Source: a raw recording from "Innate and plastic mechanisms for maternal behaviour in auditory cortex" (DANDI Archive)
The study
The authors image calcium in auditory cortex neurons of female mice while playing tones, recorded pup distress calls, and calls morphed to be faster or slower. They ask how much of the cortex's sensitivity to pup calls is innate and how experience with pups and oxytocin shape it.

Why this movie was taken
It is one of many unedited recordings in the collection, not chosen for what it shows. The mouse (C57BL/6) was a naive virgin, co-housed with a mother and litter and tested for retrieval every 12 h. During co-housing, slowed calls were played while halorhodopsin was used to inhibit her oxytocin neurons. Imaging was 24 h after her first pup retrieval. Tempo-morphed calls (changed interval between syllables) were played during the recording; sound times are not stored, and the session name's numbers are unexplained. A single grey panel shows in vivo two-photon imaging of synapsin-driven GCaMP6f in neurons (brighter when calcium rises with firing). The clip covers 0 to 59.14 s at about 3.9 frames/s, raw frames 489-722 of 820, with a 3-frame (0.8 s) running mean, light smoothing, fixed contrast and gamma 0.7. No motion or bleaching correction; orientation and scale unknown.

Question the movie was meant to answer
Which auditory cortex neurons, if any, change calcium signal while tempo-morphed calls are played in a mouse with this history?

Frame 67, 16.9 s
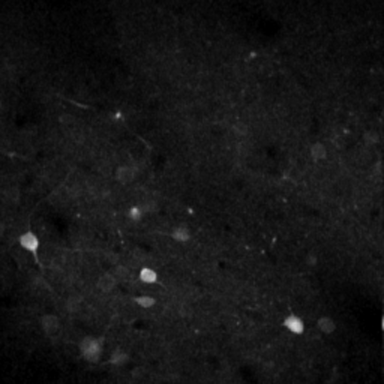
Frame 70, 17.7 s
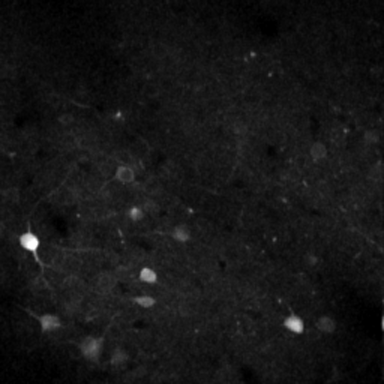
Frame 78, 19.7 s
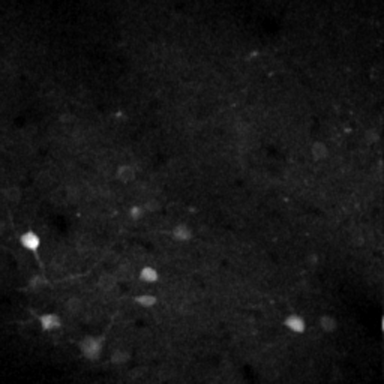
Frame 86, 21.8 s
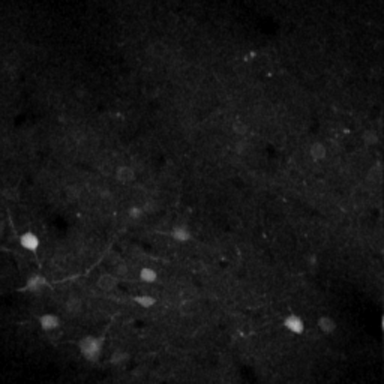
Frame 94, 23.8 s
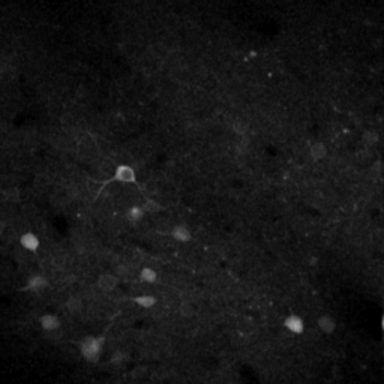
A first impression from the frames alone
A detached fibre lights with each strong burst of the outer neuron. Frames: the same straight segment is faint at 16.9 s, clear at 17.7 s, clear at 35.3 s and faint at 57.3 s. These are the outer neuron's three strong bursts. It is not evident at 18.4, 37.1 or 42.2 s. The notes do not mention it. Inference: it is probably an axon collateral or dendrite of the outer neuron that leaves and re-enters the plane, or a partner's neurite driven at the same time. Its quick loss while the soma stays bright fits rapid calcium clearance in thin processes. It would give the outer cell a reach into the group that the visible branches do not show.

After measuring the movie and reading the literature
A neuron's own branch flashes with its bursts
A thin fibre that looks separate from a bright auditory cortex neuron lit briefly at all four of that neuron's largest bursts across three recordings of one mouse, and is most likely one of the neuron's own branches running partly out of focus.

No z-stack exists, so attachment of this fibre to the outer neuron cannot be proved. What can be counted supports it: across three recordings of one mouse the fibre passed threshold at 4 of 4 large soma bursts and at 0 of 9 smaller ones, and it never did so alone.

When a cortical neuron bursts, calcium rises in its processes as well as its cell body. In one optical slice, a branch that dips out of focus looks like a loose fibre. Here a straight, smooth stretch of about 42 px brightens at frames 67-71, 138-142 and 224-225, during the three strongest rises of the outer soma. None of 1,816 same-shaped regions elsewhere follows the soma's rise so well.

Its brief glow is not special. A process visibly attached to the top of the soma fades on the same schedule, 1-3 frames to half against 10-15 for the soma; clipping of the brightest soma pixels does not explain the difference. Slower somatic than dendritic kinetics are described with GCaMP6s (PMC6974354). Why this fibre fades fast was not tested.

Two other recordings of the field repeat it: one clear event in rec_15981218, and only a correlation in rec_15981220, whose bursts were smaller in raw units.

The 'unlit gap' is probably a dim stretch. Rays from the soma show an onset-locked peak toward the fibre in all three recordings. I designed that test after two earlier ones failed in the soma's halo, and the gap's own trace shows nothing in burst 3. Continuity is therefore likely, not shown. Fibre size also did not grow from burst 2 to burst 1, though the soma's did.

A hidden co-firing partner remains the main rival. Neighbours join individual bursts, but none measured joins all three in the main movie, and none rises appreciably at the large burst in rec_15981218. An out-of-plane cell would have to match repeatedly. Drift and scan streaks fail their controls. The three-frame averaging blurs timing but could not make a fixed fibre recur in separate recordings.

Dendrite rather than axon is an inference from smoothness and kinetics. A dendrite receives input, so 'reach into the group' should not be read as output to those cells. Sound times are absent, so no link to call tempo or oxytocin can be made.

The record does not mention this; the paper could not be opened. Branches appearing as disconnected, co-active regions are a stated issue in subcellular imaging (PMC12121936). The first reader saw a true event and leaned toward the right cause. It is ordinary biology, useful for assigning one region to its cell.

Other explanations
1. Neurite of another, co-driven neuron (about 6%). For: cell (49,323) fires in burst 1 (+0.171) and correlates at 0.46; cell (136,212) rises in burst 3 (+0.215); cell (148,274) rises slightly in bursts 2-3 (+0.06) and strongly (+0.13) at rec_15981220's largest burst. Against: (49,323) is flat in bursts 2-3, (136,212) falls in 1-2, (148,274) falls in 1; at rec_15981218's large burst none of nine measured cells rises above 0.025. An out-of-plane cell was not measurable.
2. Drift or focus change exposing a static fibre (about 1%). Against: motion correlations 0.13 or less, quiet in the largest shifts at frames 193-200. Axial motion cannot be measured directly.
3. Scan-line streak or glare (under 1%). Against: same-geometry lines beside four other cells follow those cells weakly (r -0.35 to 0.20, eight lines); the fibre is slightly tilted and fades while the soma is at about 95% of peak.
4. Synaptic follower (under 1%): the one-frame delay against the rise rate is what indicator integration and 3-frame averaging give; untestable at 3.9 frames/s.
5. Chance: negligible.

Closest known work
Nearest opened: PMC6974354 (passages read; mouse V1 layer 5, GCaMP6s). Same: highly correlated somatic and dendritic transients, slower soma than dendrite kinetics, some somatic events not detected distally. Differs: auditory cortex, GCaMP6f, unknown layer, short process near the soma, no reconstruction.
PMC12121936 (passages read). Same: says one axon or dendritic branch can enter and leave the field and appear as disconnected regions, to be grouped by correlation. Differs: a method tested on hippocampal axons.
PMC12929537 (listing only, a check, not opened): back-propagating spikes evoke dendritic calcium in human layer 2/3.
PMC8387235 (listing only, a check, not opened): oxytocin and maternal behaviour; no relation to this fibre.
Left as new: only the assignment of this one fibre to this one cell; no new principle.

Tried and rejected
- First registration run failed on a library argument; redone.
- Correlation with soma brightness (r=0.44) is confounded by slow decay and picks up another fibre, at (50-100, 270-282), that peaks near frame 84; rise rate used instead.
- Pooled path through the gap: -0.01 to 0.16, below the null 95th percentile (0.29); the fibre proper gives mostly 0.25-0.32, about that level. Uninformative because the null contains other strong signals and the filter makes a halo.
- Wide-background angular scan: only a relative local peak, negative in main and rec_15981218. Replaced by the local-contrast ray test, designed after that failure, which peaks toward the fibre in 3 of 3.
- Soma clipping, streak, lateral motion and neighbour cells tested and rejected as sole causes.
- Extension to bright spots at (119,233) and (123,241): main movie only, not claimed.
- Averaging and excerpting: a 3-frame mean blurs timing by about 0.8 s but cannot create a fibre at a fixed place or its recurrence in separately recorded clips. One focal plane can make a continuous branch look detached, which is the proposed reading. Only 232 of 820 raw frames were seen.

